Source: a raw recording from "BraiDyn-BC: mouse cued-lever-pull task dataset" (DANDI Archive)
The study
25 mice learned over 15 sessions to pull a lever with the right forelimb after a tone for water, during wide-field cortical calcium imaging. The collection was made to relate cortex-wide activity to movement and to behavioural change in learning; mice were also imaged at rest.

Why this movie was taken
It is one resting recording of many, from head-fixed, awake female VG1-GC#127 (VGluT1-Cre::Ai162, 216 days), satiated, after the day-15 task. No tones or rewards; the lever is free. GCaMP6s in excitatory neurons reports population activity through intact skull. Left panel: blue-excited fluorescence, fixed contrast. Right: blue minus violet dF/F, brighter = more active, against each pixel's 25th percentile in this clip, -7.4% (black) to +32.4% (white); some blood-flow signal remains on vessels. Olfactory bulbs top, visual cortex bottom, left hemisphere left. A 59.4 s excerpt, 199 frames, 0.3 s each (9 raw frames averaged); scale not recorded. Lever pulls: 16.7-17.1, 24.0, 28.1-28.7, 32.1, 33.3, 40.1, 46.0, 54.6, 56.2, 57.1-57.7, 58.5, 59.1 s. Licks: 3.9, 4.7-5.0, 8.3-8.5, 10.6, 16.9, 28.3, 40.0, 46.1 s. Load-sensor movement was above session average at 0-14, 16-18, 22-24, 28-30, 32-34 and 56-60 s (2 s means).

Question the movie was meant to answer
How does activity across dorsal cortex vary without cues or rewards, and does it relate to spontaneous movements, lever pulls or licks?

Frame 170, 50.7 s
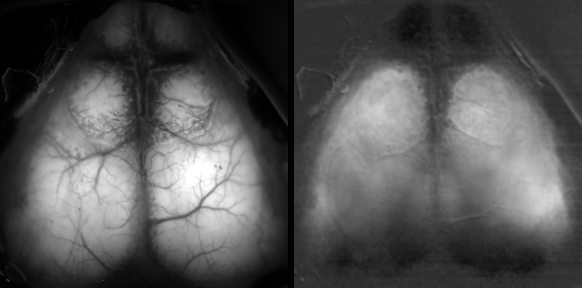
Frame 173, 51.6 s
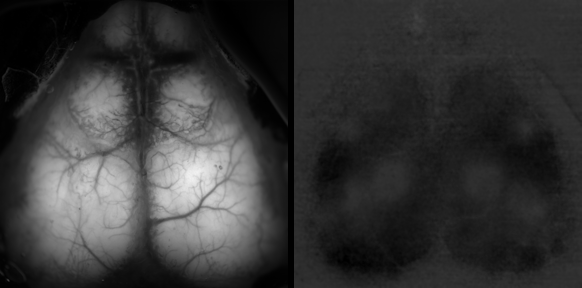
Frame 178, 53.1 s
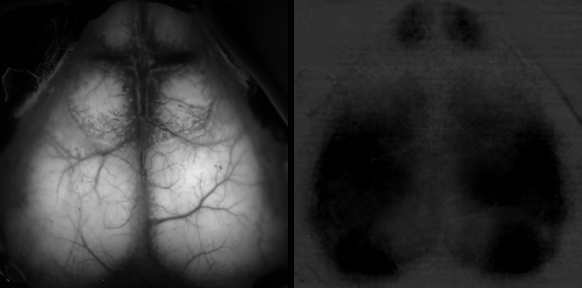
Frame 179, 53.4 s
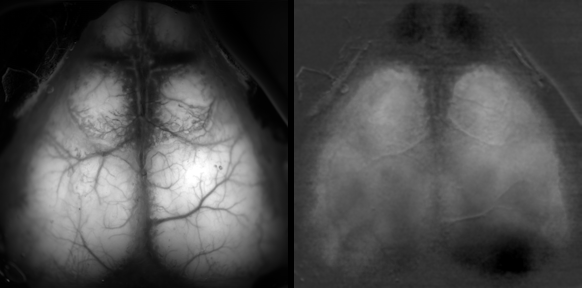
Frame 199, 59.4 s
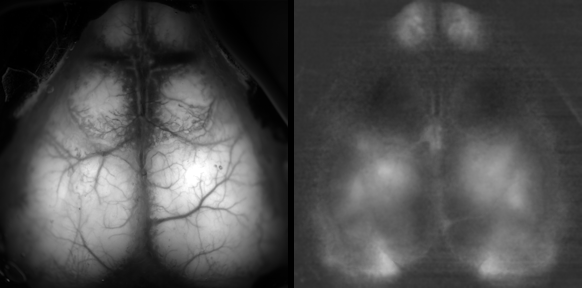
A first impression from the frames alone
Frontal motor cortex stays low while the mouse repeatedly pulls the lever. Seen: from about 55.5 to 59.4 s paired frontal areas remain depressed although pulls occur at 56.2, 57.1-57.7, 58.5 and 59.1 s and body movement is above average from 56 s, while medial somatosensory cortex is active. Frontal dark patches also accompany the 32.1 and 33.3 s pulls (32.7, 33.9 s). In contrast the frontal areas surge when no action is recorded. Inference: uncued pulls by a trained, satiated mouse may be incidental limb movements needing little superficial frontal activity, or may involve suppression of premotor cortex. A low population signal can still hide sparse or deep-layer firing.

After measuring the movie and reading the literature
Frontal cortex dim during one run of pulls
In one resting mouse the front of the cortex stays dim for the last four seconds while the mouse moves and trips the lever four times, but the same area is bright around 5 of its 7 bout-opening pulls, so pulling without frontal activity is not the rule, and a dip this deep is within chance for this recording.

What cannot be shown comes first. There is no full-rate lever trace or video, so late pulls could not be matched to others, and a frontal low this deep appears in 35% of surrogates with the same slow fluctuations. Nothing here tests whether frontal cortex is needed for a pull.

What is seen: in the last four seconds of one resting clip the mouse moves more than average and trips the lever four times while a paired frontal patch stays at -1.8% and medial somatosensory cortex at 11-13%. It is shallow. Blue light alone confirms a fall at 55.8-57.0 s (5th percentile), but after 57.3 s the frontal signal is ordinary (39th percentile) and its negative sign comes from violet subtraction; the clip's own baseline adds to the impression.

Free pulls do not generally lack frontal activity. Here 5 of 7 bout-first pulls and 0 of 5 later pulls have raised frontal peaks; in a second resting mouse 8 of 8 first and 4 of 5 later pulls do. A third shows the dark-frontal, bright-somatosensory pattern in movement, even without a recorded pull, and is below its frontal median in 7 of 7 high-movement bins; the main mouse is in only 2 of 12.

The preferred reading is a phasic bout-opening or oral response followed by ordinary quiet. First pulls exceed later pulls in 3 of 6 movies by shift test, two of them from this mouse; the other 3 do not, and the choice of gap matters. All four lick-accompanied pulls here are also bout-first, so the two causes cannot be separated, and of three first pulls without licks only one is raised. Frontal signal fell in 4 of 6 long holds, was flat in one and rose in one. Dips after surges exceed chance only in this movie, and only 4 of 9 surges here lie near a pull. I therefore give the reading 45%.

The nearest paper is the source itself: in an example task session MOs returns quickly to baseline after a pull while MOp and somatosensory cortex stay raised. Units in ALM favour licking over pulling, and some are suppressed in pulling; wide-field imaging of walking shows onset activation giving way to S1. What is left as new is one small, partly correction-dependent dip during free pulls at rest. Active frontal suppression in some mice is not excluded, at about 8%.

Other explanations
1. Licking/orofacial drive (about 25%, confounded with bout order). For: pulls with licks +4.8% (n=4) vs without -0.8% (n=8) here, peaks 11.9 vs 3.3, p=0.025; same mouse's task +4.8 (n=10) vs -3.3 (n=2). All 4 lick pulls are bout-first, so the two cannot be separated; of the 3 bout-first pulls without licks only 1 is raised (2.5, 2.4, 18.8), which favours licking. Against: rec_16131028 has 8 of 8 large bout-first responses with no lick detected.
2. Random slow fluctuation that happened to overlap pulls (about 12%). For: surrogate p=0.35. Against: a like spatial pattern recurs in rec_16131108 movement bouts.
3. Active frontal suppression during sustained movement (about 10%). For: blue-only fall to the 5th percentile at 55.8-57.0 s; 7 of 7 high-movement bins low in rec_16131108. Against: 2 of 12 in the main movie, 1 of 4 in rec_16131028; correlations differ in sign and none is significant.
4. First reader's view that free pulls need little frontal activity (about 4%). For: 7 of 12 pulls here are at or below the chance median. Against: 5 of 12 here and 12 of 13 in rec_16131028 are raised. Necessity is not tested by imaging.
5. Violet subtraction/clip baseline (about 4% for the whole; likely explains the sign after 57.3 s).

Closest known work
Nearest: PMC12307678 (opened): same dataset; MOs returns fast, MOp/somatosensory stay up after pulls in an example task session. Left over: a frontal value slightly below baseline during one run of free pulls at rest, within chance for its trace.
PMC10255067 (opened passages): single units in mouse ALM (partly overlapping RFA) during spontaneous licking and handle pulling; more cells respond to licking than forelimb action and some pyramidal neurons are suppressed during pulling. Differs in method and scale.
PMC10120783 (opened passages): wide-field imaging of spontaneous walking; widespread activation at start diminishes in steady walk, when S1 is most active; M2 below rest not reported in the passages read.
PMC9671502 (opened passages): uncued rewarded pulls; motor cortex inhibited from about 5 s before. Differs in timing and reward.
PMC4749564 (opened passages): cortical inhibition blocks trained prehension, leaves untrained forelimb movements unaffected; a causal test, not free-pull imaging.
PMC8285666 (abstract only): transient suppression of orofacial sensorimotor cortex in a delayed licking task.

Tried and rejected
Display clipping: none at black. Two-dimensional view of a 3-D brain, and scattering from deeper or neighbouring tissue: cannot be separated, but patch and neighbours move oppositely. Averaging: 0.3 s bins of 9 raw frames can hide brief transients and order within 0.3 s, but not create a 4-s low. Excerpt: the 25th-percentile baseline belongs to this 59.4-s clip, so 'below baseline' is partly a product of excerpting; the episode is also cut by the clip end. Violet subtraction: rejected for 55.8-57.0 s, accepted for the sign after 57.3 s.
Frontal response to all pulls in the main movie: +1.1%, shift p=0.17; rec_16131108 -1.5%, p=0.75 (low side 0.25). The same measure finds the medial response here (+6.5%, 0 of 2000 shifts as large) and frontal responses in the other 4 movies (p=0.004-0.012), so it can detect them.
General frontal suppression by movement: r=+0.31, -0.45, +0.22 in 3 resting mice, p=0.21, 0.11, 0.25. General post-surge dip: 1 of 6 movies. My first version gave only the day-15 holds and rank tests that ignored slow correlation; both are corrected here with a check. Searches found no exact match.

